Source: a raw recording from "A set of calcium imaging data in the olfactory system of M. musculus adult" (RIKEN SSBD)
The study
In vivo two-photon GCaMP imaging of sensory neurons, their axon terminals in olfactory bulb glomeruli, and mitral/tufted cells. The collection was made to compare activity during nasal airflow with activity during odors at several dilutions.

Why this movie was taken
It is one of many trials, here with increased nasal airflow (rates unknown); a companion trial uses amyl acetate. It shows olfactory bulb glomeruli; the labelled structures are inferred to be mitral/tufted cell dendrites. GCaMP (variant not recorded) brightens when calcium rises. Artificial sniffing is inferred at one cycle per 0.6 s. Stimulus times are not recorded; onset near 43 s is inferred from sampled trials of the series, and the end is unknown. Both panels show the same 402 x 24 µm strip, 0.66 µm per displayed pixel. Top: gray fluorescence, lightly smoothed. Bottom: dF/F against the 36-41 s mean (4 µm blur): black no change, red +30%, yellow +80%, white +150% or more, blue -25%, cyan -50%. The 270 frames, 0.104 s apart, each average 3 scans and cover 36.0-63.9 s of a 70 s recording. Motion and bleaching are uncorrected, and detector offset is not subtracted. The trial was not chosen for its content and may be uneventful.

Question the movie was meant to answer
Does glomerular calcium change when nasal airflow increases, and if so where, when and in which direction?

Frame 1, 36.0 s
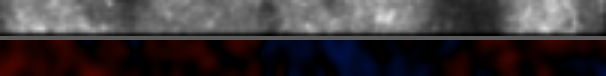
The mouse olfactory bulb gathers its input in glomeruli, where axons of sensory neurons expressing the same odorant receptor converge onto the apical dendrites of mitral and tufted cells, surrounded by inhibitory periglomerular and short-axon cells. Here GCaMP probably fills mitral/tufted dendrites, so its brightness reports calcium entering through glutamate receptors and voltage-gated channels as these cells are excited. The strip crosses about four bright neuropil territories, probably separate glomeruli. The dimmer gaps between them, the widest nearly 50 µm across, probably hold juxtaglomerular cell bodies or vessels with little labelled dendrite.

Many sensory neurons respond to mechanical force as well as odor, so stronger airflow could excite some glomeruli without added odorant, while lateral inhibition could quiet others. The trial tests which happens, and where.

The network is now at rest under ongoing artificial sniffing, about 7 s before the inferred onset. The dendrites already fluoresce, which reflects indicator level as much as resting calcium. Calcium departs only slightly from baseline: patches in the first two territories and near the last lie a little above it, and much of the third a little below. This may be spontaneous or sniff-phased activity, or noise and slight motion; one 0.1 s frame cannot separate them.

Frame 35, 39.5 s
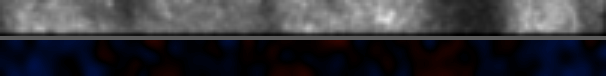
The glomerular network is at rest, but its calcium is already paced by the artificial sniff. The first and last territories each rise and fall about once every 0.6 s, typically by 5–7% from trough to peak and at most to about +9% in the last near 36.2 s, while their means stay near baseline. Each inhalation probably drives a small burst of glutamate from sensory axons, and dendrites that share this input, electrically coupled in other work, swing together. In other mice these output cells also lock to sniffing without added odor (PMC7378796).

The territories do not share one phase. The first crests about 0.1 s before the last, whereas the second and third swing only about 3% and crest 0.1–0.2 s after it, so at 38.9 s the last dips while the second rises. Sniff-locked tissue movement could add to the small ripples in the second and third. Glomeruli with different input timing would give this order.

No territory shows a sustained rise or fall, and uniform bleaching would not give opposite phases. Any response must exceed this rhythm and persist.

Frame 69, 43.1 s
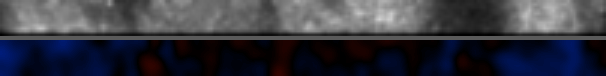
Sniff-paced calcium ripples continue in every territory, and no excitatory response to airflow has appeared. The first territory has not settled into a steady deficit: it falls to about -5% and climbs back above or to baseline with the sniff, reaching about +3% near 41.0 s and +1% near 42.7 s. Its average does sag slightly, by about 3% across the interval. Because this slide precedes the inferred onset near 43 s, increased airflow did not start it. Spontaneously weaker sensory drive could lower dendritic calcium, but slow tissue drift or local bleaching could also dim this territory.

The last territory keeps the same period, dipping to about -5% at 40.1 s, cresting near +4% at 41.7 s and sinking to about -6% at 43.1 s. These lows are troughs between inhalations, when glutamate release probably pauses, and not suppression. The second and third territories make smaller swings with later peaks and do not build. At 43.1 s, a response to airflow may simply not have had time to develop.

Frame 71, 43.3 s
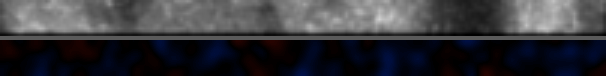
The first glomerular territory returns to baseline within about 0.2 s, the rising half of another sniff cycle: its deficit is still present at 43.2 s but breaks up, and by 43.3 s only faint, mixed departures remain. The last territory recovers from about -6% to -2% slightly later, keeping its place behind the first, while small patchy rises in the second and third at 43.2 s disappear. No territory has risen clearly above its resting range, so this is ordinary cycling and not yet an airflow response.

So quick a reversal cannot be bleaching or slow drift. Dendritic calcium probably rises again as sensory input returns with the inhalation, fast enough for GCaMP to follow within a third of a cycle. Brief tissue motion could add to it, but the spacing matches the cycles before it.

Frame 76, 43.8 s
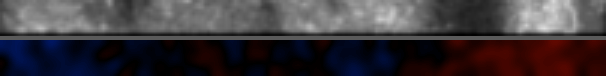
Calcium has probably begun to rise in the last glomerular territory, the first candidate excitatory response to airflow. A faint rise there at 43.5 s, to about +4%, is the size of an ordinary sniff crest and fades by 43.7 s, but by 43.8 s nearly the whole territory is about 8% above baseline and its raw fluorescence brightens. Mechanically sensitive sensory neurons could be driving more glutamate release onto these dendrites about 0.8 s after the inferred onset. The neighbouring dim gap rises too, perhaps through sparse dendrites or out-of-focus light from active neuropil, though tissue motion could also do this. One resting sniff near the start rose as high, so a single frame cannot settle it; the rise must persist.

The first territory moves the opposite way, falling from 43.5 s, deepest at about -7% near 43.7 s and slightly recovering by 43.8 s. This low comes one sniff after that of 43.1 s and continues its resting rhythm. Lateral inhibition is not needed to explain it, and the fall starts before the last territory's broad rise. The third territory's slight rise at 43.5–43.6 s is likewise a normal sniff crest.

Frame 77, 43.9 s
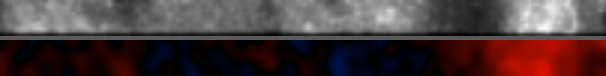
Mitral/tufted dendrites in the last glomerular territory are now strongly excited relative to rest. Their calcium signal climbs from a faint rise at 43.8 s to nearly +30% in places by 43.9 s, beyond any earlier fluctuation. The increase fills the bright neuropil and falls off steeply into the dim gap beside it, as expected if one glomerulus receives a shared burst of sensory glutamate, perhaps amplified by coupling between its dendrites. The territory's raw texture brightens in place, so sideways motion is unlikely, though a focus shift is not excluded. Airflow is the probable trigger, about 0.9 s after the inferred onset; whether the rise lasts or follows each sniff is still open.

The first territory returns to slightly above baseline while the last one intensifies, which weakens lateral inhibition as the cause of its dip. Its recovery comes about 0.6 s after the one at 43.3 s, again fitting a sniff rhythm. Part of the third territory stays slightly below baseline, within its resting range.

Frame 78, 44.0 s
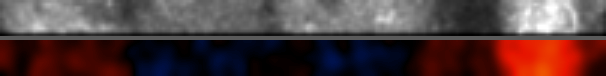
The mitral/tufted dendrites of the last glomerular territory are still taking up calcium faster than they clear it. Their signal passes +30% across most of the neuropil and reaches roughly +45% in the brightest part by 44.0 s, with no sign of slowing over three successive frames. A climb of about 0.3 s suggests continuing glutamate release from sensory axons, probably with voltage-gated calcium entry as the dendrites fire, although the indicator's own lag also stretches the rise.

The strong excitation is confined to this glomerulus. The faint rise in the adjacent gap barely changes while the territory climbs, so light spilling from the active neuropil explains little of it.

The first territory is now a second candidate. It climbs from about -7% at 43.7 s to +7% at 44.0 s across its whole width, a faster and larger rise than any of its resting sniff cycles. Its sensory axons may also answer the airflow, more weakly. The second and parts of the third territory sit just below baseline, within resting range, so surround inhibition is not shown. Such selectivity fits receptor types that differ in sensitivity to airflow, but a single burst could still be one strong sniff.

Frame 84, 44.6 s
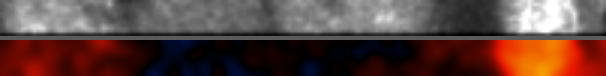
Two glomeruli now respond to the airflow, one strongly and one weakly. In the last, the mitral/tufted dendrites shift from a rapid climb to a rippling plateau: the core gains little after reaching almost +50% at 44.1 s, sags at 44.3–44.4 s, then rises again to about +55%, locally +60%, by 44.6 s. The second rise starts about one sniff after the first, so sensory axons probably deliver a fresh pulse of glutamate before the dendrites clear the previous calcium load. GCaMP's slow decay would help bridge the cycles, but cannot cause renewed brightening.

The first territory pulses in step, to about +10% at 44.1 s, down to +5% at 44.3 s and up to +13% at 44.6 s. That is more than twice its highest resting crest and spans the whole territory up to its border, so it is probably a real but weaker excitation; its own raw brightness rises too. Receptor types differing in mechanosensitivity could set the two strengths; in other work airflow drives sensory axons in about half of glomeruli, to varying degrees (PMC13116878). The second and third territories stay near rest, showing neither excitation nor sustained inhibition.

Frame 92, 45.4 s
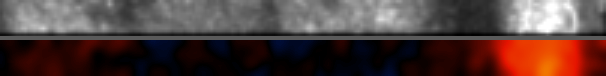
The last glomerulus follows its sniff-paced rhythm on top of a sustained calcium elevation. Its mitral/tufted dendrites hold about +55% in the core through 44.7 s, fall to roughly +35% at 45.0 s, then climb to near +50% by 45.3 s before easing slightly. These swings of about 13% are more than twice the resting sniff swing, so each inhalation probably now releases more glutamate. Between pulses, calcium extrusion and GCaMP's decay leave the signal well above rest. The newest peak is a little lower, perhaps through early adaptation or presynaptic inhibition of the axons, but one cycle cannot establish a decline.

The first glomerulus weakens to about +6% at 44.9 s, makes a third pulse to about +11% at 45.2 s and falls to about +5% by 45.4 s. It crests and dips about 0.1 s before the last, as it did at rest, so the two share a sniff-paced drive with different timing; the broad, even change within each argues against sideways motion. The second and third territories show only swings of a few percent around rest, with no inhibition.

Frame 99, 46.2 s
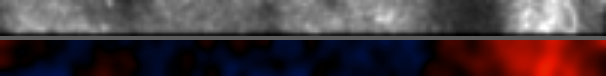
The last glomerulus is losing part of its airflow response, although its mitral/tufted dendrites remain excited well above rest. Their core signal falls from almost +50% to about +30% by 45.6 s, makes another sniff pulse to nearly +40% near 45.9 s, and sinks to roughly +25% by 46.2 s. Peaks and troughs alike are lower than those before, at the same 0.6 s spacing, so calcium clearance now outpaces the renewed input. Sensory-axon adaptation, presynaptic inhibition by periglomerular cells or weakening airflow could explain this. Slow bleaching probably contributes little to so fast a fall.

The first territory loses its weaker response altogether: it stays only 3–4% above baseline from 45.6 to 45.9 s, with barely a pulse, and lies slightly below baseline by 46.2 s. Its excitation therefore lasted only about 2 s, and fast adaptation of this input is a reasonable guess. The second and third territories dip slightly at 45.5–45.7 s, partly recover near 46.0 s and dip again by 46.2 s, small swings that fit their delayed sniff phase; sustained suppression is not established.

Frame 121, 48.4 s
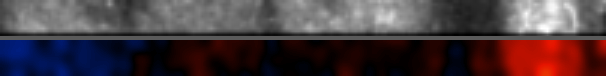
The last glomerulus settles into a lower but maintained airflow response, its mitral/tufted dendrites pulsing once per sniff. Four crests follow at about 46.5, 47.1, 47.7 and 48.3 s, each near +30% across the territory, with troughs near +20% between them. The swing of about 10% is still roughly twice that at rest. The earlier loss has therefore slowed, probably as partial adaptation or presynaptic inhibition comes into balance with recurring sensory input.

The second and third territories also ripple with the sniff, by about 3%, cresting about 0.1 s after the last. Weak shared sniff drive or sniff-locked movement could do this, and it argues against sustained inhibition there.

The first territory diverges: its average slips below baseline after 46.2 s, and the deficit deepens and spreads from 47.7 s to about -8% by 48.4 s. Reduced sensory drive or lateral inhibition is plausible. Local drift remains possible, since its average had already begun to slide before the airflow; uniform bleaching is unlikely, because its neighbours do not dim with it.

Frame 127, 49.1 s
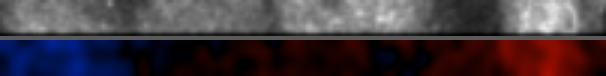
The last glomerulus completes another sniff-length calcium cycle. Its mitral/tufted dendrites fall from almost +30% in the core at 48.4 s to about +20% at 48.5 s, regain nearly +30% by 48.8–48.9 s, then drop to roughly +15% by 49.1 s. Lows about 0.6 s apart fit renewed glutamate release with each sniff, then clearance. The flanks fade by 49.0 s while the core stays high, so dendrites within the glomerulus may differ in input or calcium handling.

The first territory stays at about -7 to -10% throughout this cycle, with the deficit ending near its border. That favours sustained loss of sensory drive or inhibition over a recurring low phase, though local drift could do the same.

The second and third territories dip weakly until 48.8 s, then rise slightly by 49.0–49.1 s as the last one falls. They pass through the same sniff cycle about 0.1–0.2 s later, as they did at rest, so their opposite direction at this moment reflects phase and not inhibition by the active glomerulus.

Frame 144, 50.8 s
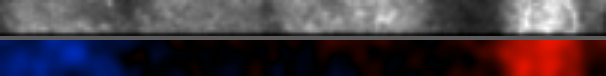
The last glomerulus keeps its airflow response at a lower level, with a pulse in every sniff cycle. Its mitral/tufted dendrites crest at about +20% near 49.5 and 50.1 s, fall to +11–14% between sniffs, and reach about +25% across the neuropil at 50.7–50.8 s. Lower crests than at 48.4 s fit weaker glutamate release per sniff after partial adaptation. The last crest is the largest of the three, a modest cycle-to-cycle variation in drive; a real recovery would need to persist.

The second and third territories alternate, slightly below baseline at about 49.4, 49.9 and 50.5 s and near it in between, keeping the sniff period and their small lag. Weak sniff-locked input is plausible, although movement at the same rhythm could contribute.

The first territory keeps its deficit through all these phases, about -10% and locally near -18% by 50.8 s. Lost sensory drive or sustained inhibition remains plausible; in other work, calcium suppression in these cells was nearly always matched by reduced glutamate input (PMC8059884). Local drift or focus change is still not excluded.

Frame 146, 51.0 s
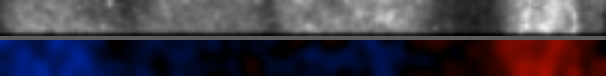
The last glomerulus loses its latest calcium pulse within about 0.2 s, so the brightening at 50.8 s was probably one sniff's input and not a lasting increase in airflow drive. Its mitral/tufted dendrites fall from about +25–28% to +20% at 50.9 s and roughly +15% at 51.0 s, back to the floor of recent cycles. Glutamate release has probably paused between inhalations while the dendrites clear calcium. The fall is not uniform: one patch of neuropil stays brighter at 50.9 s, but it does not last long enough to suggest a distinct dendritic compartment.

The second and third territories slip slightly below baseline by 51.0 s, about half a second after their low at 50.5 s, which again fits weak sniff-locked input. Because they dim along with the last territory, a small breathing-related focus shift could contribute. The first territory stays about 10–15% below baseline without deepening, so its deficit continues to be largely independent of this cycle.

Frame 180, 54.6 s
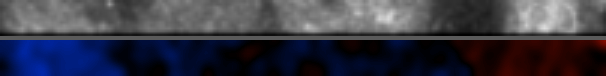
The last glomerulus keeps losing its airflow response while still pulsing with every sniff. Its mitral/tufted dendrites crest at about +22% near 51.2 s, +15–19% from 51.9 to 53.1 s and only about +12–14% at 53.6 and 54.3 s, while the troughs sink from about +15% at 51.0 s to +6–11% and reach +5% at 54.6 s. Both the standing elevation and the extra size of each pulse are therefore shrinking; by 53.6–54.3 s the swing is close to its resting size of about 5%. Continued adaptation of sensory axons, presynaptic inhibition or weaker airflow could each explain this.

The low value at 54.6 s is a trough and does not mean the response is over. The remaining signal is patchy at times, strongest in a narrow band of neuropil at 53.4–53.9 s, perhaps a few dendrites still receiving stronger input.

The first territory stays about 10–13% below baseline as the last one fades. If the last glomerulus were driving lateral inhibition there, some release might be expected, so local drift or lost sensory drive gains weight. The second and third territories ripple near or slightly below baseline.

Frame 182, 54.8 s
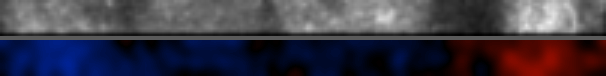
The last glomerulus takes up calcium again with the next sniff, so airflow-driven or ordinary sniff input still reaches its mitral/tufted dendrites. From the trough of about +5% at 54.6 s, the signal rises first in patches at 54.7 s, then across most of the neuropil to about +15% in the core, locally nearly +20%, by 54.8 s. A rise this fast suggests a new pulse of glutamate from sensory axons, as in earlier sniff cycles. It is smaller than the pulses near 44–45 s and little larger than those of the resting state.

The adjacent dim gap changes much less than the glomerulus and includes a spot at or slightly below baseline by 54.8 s. Shared background drift is therefore an unlikely cause, although undetected offset mutes fractional changes in dim tissue and a brief focus shift could contribute.

The first territory remains roughly 10–15% below baseline, and the second and third slightly below, with no clear response at this phase of the pulse.

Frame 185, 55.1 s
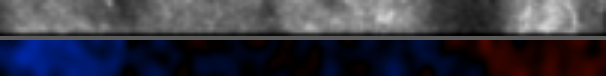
The last glomerulus completes another sniff-length cycle, and between pulses its mitral/tufted dendrites now return almost to rest. Calcium holds near +15% in the core at 54.9 s, slips to about +10% by 55.0 s and reaches only about +4% by 55.1 s, roughly one cycle after the previous trough. Glutamate release has probably paused between inhalations while the dendrites clear calcium. So quick a fall requires a fast indicator, or some help from tissue motion.

This swing, about 10% in the core, is smaller than the 15–20% seen there near 44–45 s. The standing elevation has faded more steeply than the pulses, but the pulses themselves are approaching their size before the airflow. Adaptation or reduced airflow may therefore have removed most of both components, leaving mainly the sniff-timed input that was present at rest.

The second and third territories drift up toward baseline as the last glomerulus falls, keeping their later phase, which argues against one shared focus shift. The first territory keeps its 10–15% deficit, ending near its border, with no sign of following the cycle.

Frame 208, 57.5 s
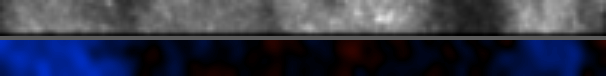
The last glomerulus loses its remaining elevation, and its mitral/tufted dendrites pass through rest to below baseline. Sniff crests shrink from about +8% across the territory at 55.5 s to +6% near 55.9 s; then the signal drops to zero at 56.3 s, makes a weak crest at 56.6 s and reaches about -8 to -10% throughout by 57.5 s. This fall of some 14% in 1.5 s is steeper than the slow decline before it, so it looks more like withdrawal of drive than further adaptation. The increased airflow probably ended near 56 s: in the companion odor trial, the same glomerulus collapses at that time.

Once the extra drive is gone, adapted sensory axons may release less glutamate than during baseline sniffing, or inhibition outlasting the response may lower calcium. The bright third territory stays near baseline, so general dimming does not explain this. A curved bright process near the glomerulus's far edge fades too, through lower calcium or a focus shift. Brief dips occurred here before onset, so suppression must persist.

The first territory deepens slightly, from about -11 to -15%, as the last one's excitation disappears, further weakening lateral inhibition from that glomerulus as its cause. The second hovers near baseline.

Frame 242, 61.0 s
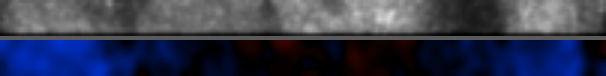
The last glomerulus remains below its pre-airflow level, so the dip at 57.5 s was not just a momentary trough. Its mitral/tufted dendrites still pulse with the sniff, but on a lowered floor: crests reach only about -6 to -8%, near 58.5, 59.6, 60.2 and 60.8 s, and troughs sink to -10 to -13%, so the signal never regains rest. The swing of roughly 4% is similar to or slightly smaller than that before the airflow. Sensory axons therefore probably still release glutamate with each inhalation, but standing drive is reduced. Adapted axons may be releasing less than before the airflow increase, or inhibition may be outlasting the excitation.

The bright third territory ripples around baseline, near +4% at 58.0 and 58.6 s and -4% at 60.0 s, so uniform bleaching is unlikely, though local focus drift remains possible.

The first territory holds a 13–16% deficit, and the second lies slightly below baseline, at about -2 to -7%. Neither shows recovery or a new response.

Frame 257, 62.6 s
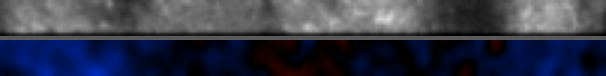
The last glomerulus stays below its pre-airflow level, but its deficit becomes shallower. Its mitral/tufted dendrites hold near -10 to -12% through 61.8 s, with only a weak crest at 61.4 s, then ease to about -5% at 62.1 s, deepen to -9% at 62.3 s and ease again by 62.6 s. The later shallow points are one sniff apart and continue the earlier cycles, so sensory input probably still pulses, although no crest reaches rest. The rising floor suggests that sensory axons are recovering from adaptation or that lingering inhibition is lifting; a small focus shift remains possible.

The third territory rises slightly at 61.5 s, while the last is still low, and returns to around baseline by 62.3 s, so the two do not share one movement or drive. The first keeps a deficit of about 12–15% until 62.3 s and looks slightly shallower, near -10%, at 62.6 s, too briefly to call recovery. The second remains slightly below baseline.

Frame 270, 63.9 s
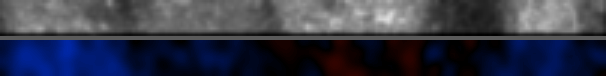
The last glomerulus ends the movie still slightly below its pre-airflow level, with a small sniff-paced ripple. Its mitral/tufted dendrites lie near -8% at 62.8 s, rise to about -4% at 63.2–63.3 s, fall to -9% at 63.5 s and ease to -7% by 63.9 s. Shallow points near 62.1, 62.7 and 63.3 s keep the 0.6 s sniff spacing, so weak sensory pulses probably continue on a lowered floor left by adaptation or lingering inhibition; focus drift remains possible.

The first territory stays about 10–15% below baseline, with perhaps a slight easing since 60 s. The second and third rise faintly at 62.8 s, dip by 63.7 s and partly recover, within their small sniff ripple.

Across the trial, two glomeruli show excitation, both beginning about 0.8–0.9 s after the inferred airflow onset. The last responds strongly, fades over some 12 s and drops quickly near 56 s, probably when the airflow increase ends. The first rises by at most about 13% and loses this within 2 s, then declines below baseline. That decline is the main candidate for suppression, but it continues a slide that began before onset, and without motion and bleaching correction it is not established.

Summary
In each olfactory bulb glomerulus, sensory axons sharing one receptor type release glutamate onto mitral/tufted dendrites, while local interneurons restrain both. GCaMP, probably in those dendrites, reports the resulting calcium. From 36 to 43.7 s, about four glomerular territories rippled around rest with the 0.6 s sniff, by about 5–6% in the first and last and 3% in the second and third. The last territory then began to rise at 43.8 s, neared +30% in places by 43.9 s and reached about +55%, locally +60%, in its core by 44.6 s, with sniff pulses of about 13%. Its elevation fell to about +25% by 46.2 s and faded unevenly, its pulses shrinking to about 5%, their resting size, by 54–56 s. It dropped quickly after 56 s and lay slightly below baseline from 57 to 63.9 s, still rippling. The first territory pulsed to +10–13% from 44.1 to 45.2 s, returned to baseline by 46 s, lay near -8% by 48.4 s and reached -15% by 57.5 s. The second and third showed no sustained response.

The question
The movie answers largely yes. Glomerular calcium increased strongly in the last territory and weakly and briefly in the first, both from about 43.8–43.9 s and both beyond all earlier sniff ripple. The timing fits increased airflow, but onset is inferred, so the cause is probable and its latency uncertain. Most of the decline comes before 56 s, while airflow was probably still raised, and so favours adaptation or presynaptic inhibition. The quick drop near 56 s probably marks airflow offset, since glomeruli in the companion odor trial collapse then too. Decreases appear in the first territory (after about 46–48 s) and in the last after offset. A similar first-territory sequence and last-territory undershoot occur in the odor trial, but the first territory's slide began before onset in both, and uncorrected motion and bleaching leave suppression unproven.

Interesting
First, each glomerulus keeps its own sniff phase: the first leads the last by about 0.1 s, and the second and third trail it by about 0.1–0.2 s, before, during and after the airflow, with the same resting order in the odor trial. Different input timing could cause this. Confidence is high for the rhythm and moderate for its neural origin in the second and third, where sniff-locked movement of about 0.1 µm may contribute. A calcium-insensitive red marker and recorded sniff phase would test it.

Second, the last glomerulus's standing elevation fell faster than its pulses, but both returned toward their resting size by 54–56 s. Steady and phasic drive may adapt at different rates. Confidence is moderate, from one trial; repeated trials at several flow and sniff rates, with presynaptic imaging or GABA-B receptor block, would separate axonal adaptation from inhibition.

Third, the first glomerulus was excited for only about 2 s and then fell below baseline, and its deficit did not lift as the last one's response faded. This argues against lateral inhibition driven by that response; in other work, suppression in mitral/tufted cells nearly always matched reduced glutamate input (PMC8059884). Lost sensory drive, inhibition from unseen glomeruli, bleaching or local drift remain. Confidence in a biological cause is low to moderate; glutamate imaging and airflow-free controls would help.

